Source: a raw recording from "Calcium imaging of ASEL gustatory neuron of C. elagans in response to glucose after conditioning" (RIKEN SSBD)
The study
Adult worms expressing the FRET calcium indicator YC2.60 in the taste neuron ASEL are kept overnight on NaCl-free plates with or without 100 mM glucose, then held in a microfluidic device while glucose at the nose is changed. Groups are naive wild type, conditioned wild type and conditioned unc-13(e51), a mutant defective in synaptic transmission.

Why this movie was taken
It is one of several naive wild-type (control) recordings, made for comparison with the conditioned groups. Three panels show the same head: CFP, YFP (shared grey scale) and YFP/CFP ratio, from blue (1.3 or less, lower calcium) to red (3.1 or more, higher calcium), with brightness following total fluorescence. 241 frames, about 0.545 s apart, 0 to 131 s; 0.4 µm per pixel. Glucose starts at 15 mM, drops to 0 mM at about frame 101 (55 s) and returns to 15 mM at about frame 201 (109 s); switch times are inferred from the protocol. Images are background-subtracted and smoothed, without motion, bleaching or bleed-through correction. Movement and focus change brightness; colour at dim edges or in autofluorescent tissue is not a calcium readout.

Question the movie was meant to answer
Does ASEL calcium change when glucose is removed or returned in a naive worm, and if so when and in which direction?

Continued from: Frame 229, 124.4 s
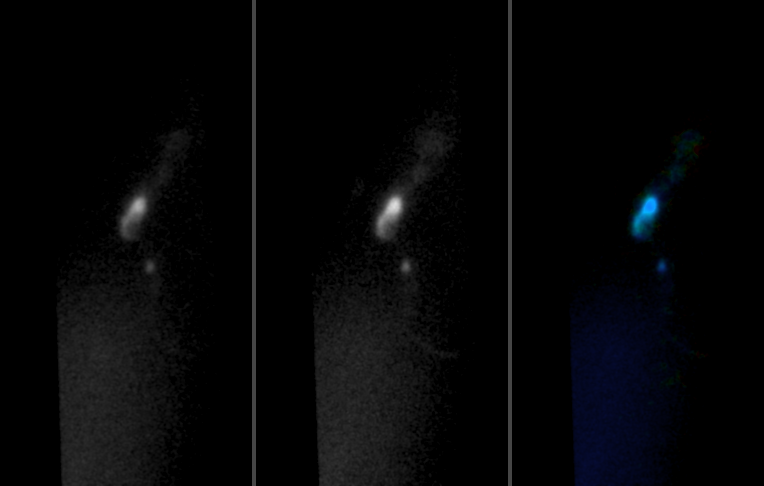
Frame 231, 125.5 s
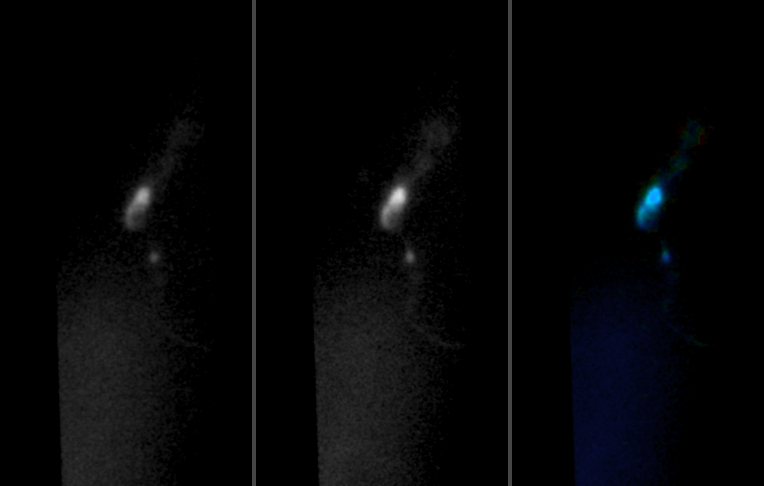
The worm ends its backward pull and starts to push its head noseward, while ASEL probably stays in its low-calcium state about 16 s after the expected return of glucose. The soma, the spot behind it and the curved strand barely move until 125.0 s, then advance together by about a fifth of the soma's length, as a switch in muscle contraction would produce.

The front of the soma regains a slightly higher YC2.60 ratio by 125.0 s, as the retraction stops, and keeps it. The front's lower value at 124.4 s was therefore probably a movement effect rather than calcium loss. A tiny calcium entry is possible, but the rear shows no matching rise, and neither channel shows a clear opposite change. The spot, possibly axon, dips at 125.0 s and recovers by 125.5 s, which is no more than noise in so dim a process.

The low thus persists through another reversal of head movement, so the worm's movement does not set ASEL's calcium level.

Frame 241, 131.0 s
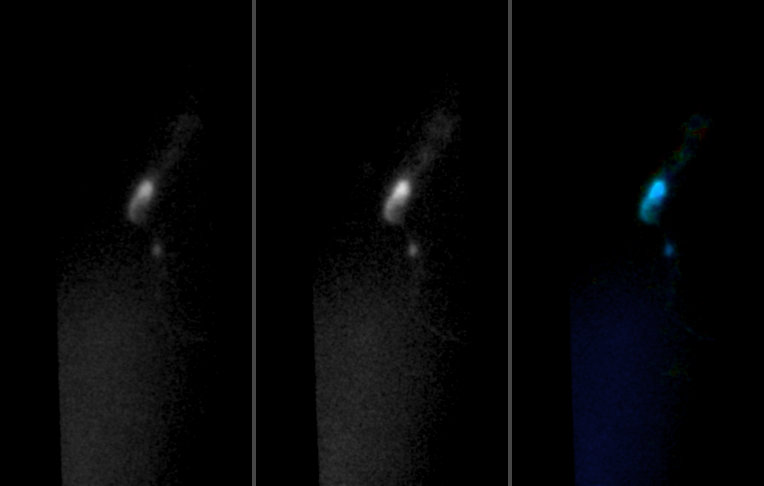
ASEL stays in its low-calcium state to the end of the recording, about 22 s after the expected return of glucose. The soma's YC2.60 ratio is flat at about 1.62, with only flicker from frame to frame, and the spot, possibly axon, is flat too. The head finishes its noseward push by about 127 s, then stays nearly still, so the low no longer depends on readings taken during movement.

This level matches the range before glucose removal, about 1.6 to 1.7, so calcium entry and extrusion have returned to the balance seen in the first period of 15 mM glucose. Low calcium in glucose and higher calcium in its absence is the pattern expected if glucose suppresses ASEL.

Overall, this naive worm shows a partly transient rise around glucose removal and a slow return to baseline around its restoration. Three other naive worms also rise at the first switch and end near their own pre-removal level, so spontaneous swings are an unlikely explanation. Glucose is the probable cause, though without a mock switch flow or osmotic change is not excluded.

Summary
ASEL samples chemicals through its nose cilium and signals through an axon in the nerve ring. YC2.60 reports its calcium, which reflects the balance between channel entry and extrusion. In constant 15 mM glucose, calcium was unsettled: the soma's ratio fell from 1.9 to 1.7 between 2 and 8 s, drifted to 1.6 by 24.6 s, stayed there until 34.4 s, jumped by 35.5 s, dipped near 40.4 s and settled near 1.7 from 47 s. Around glucose removal it rose modestly by 54.0 s and then steeply to about 3.0 by 56.2 s, with CFP falling as YFP rose, so calcium truly increased. It fell to about 2.2 by 72 s and levelled off, keeping roughly 40% of the rise. A trough of about 1.85 at 88 to 90 s reversed by 93 s. From about 103 s the ratio declined, rebounded briefly at 108.6 to 109.7 s, then fell to about 1.7 by 119.0 s and 1.62 at the end. Head movements near 100 and 124 s brought no clear soma calcium change.

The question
Probably yes, in both directions: ASEL calcium rises when glucose is removed and falls when it returns. The jump between 54.6 and 56.2 s is the largest event, and three other naive worms show the same steep rise within about 1 s of that time. After the return, calcium falls over about 10 s to the pre-removal level without a surge, and those three worms also fall around the return and end near their own baselines. The rise is better established than the fall, because here a small rise at 54.0 s and a decline from 103 s came before the inferred switches. CFP rose as YFP fell after 110 s, so bleaching alone does not explain the fall. Inferred timing and the lack of a mock switch leave flow or osmotic change at the nose as the main alternatives to glucose itself.

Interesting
1. ASEL's calcium fluctuates without any switch, as at 34 to 43 s and near 88 s. This could be intrinsic excitability or network input. I am confident of the swings, not their source; other naive worms range from nearly steady to much larger swings. Constant-glucose recordings in naive wild type, unc-13 and peptide-release mutants such as unc-31 would help separate these. One conditioned unc-13 worm still surged at removal, so that response probably does not need synaptic input, at least after conditioning.

2. The spot behind the soma changes about 1 s before the soma through the surge, its decay and the trough near 88 s. If it is axon, calcium may exchange faster there, so output could be briefer than soma signals suggest. Confidence is moderate, because it is dim and unidentified, and its single-frame dips are noise. Faster volumetric imaging with a membrane marker would test this.

3. After the surge, calcium stayed above its pre-switch level for the whole glucose absence, even in the trough, and did so in the three other naive worms. ASEL might encode both the change and the continued absence. Confidence is moderate, since slow recovery from one large event would look similar. Longer removals, mock switches, osmotically matched sorbitol and tax-4 mutants would test glucose dependence and the cGMP channel's role.

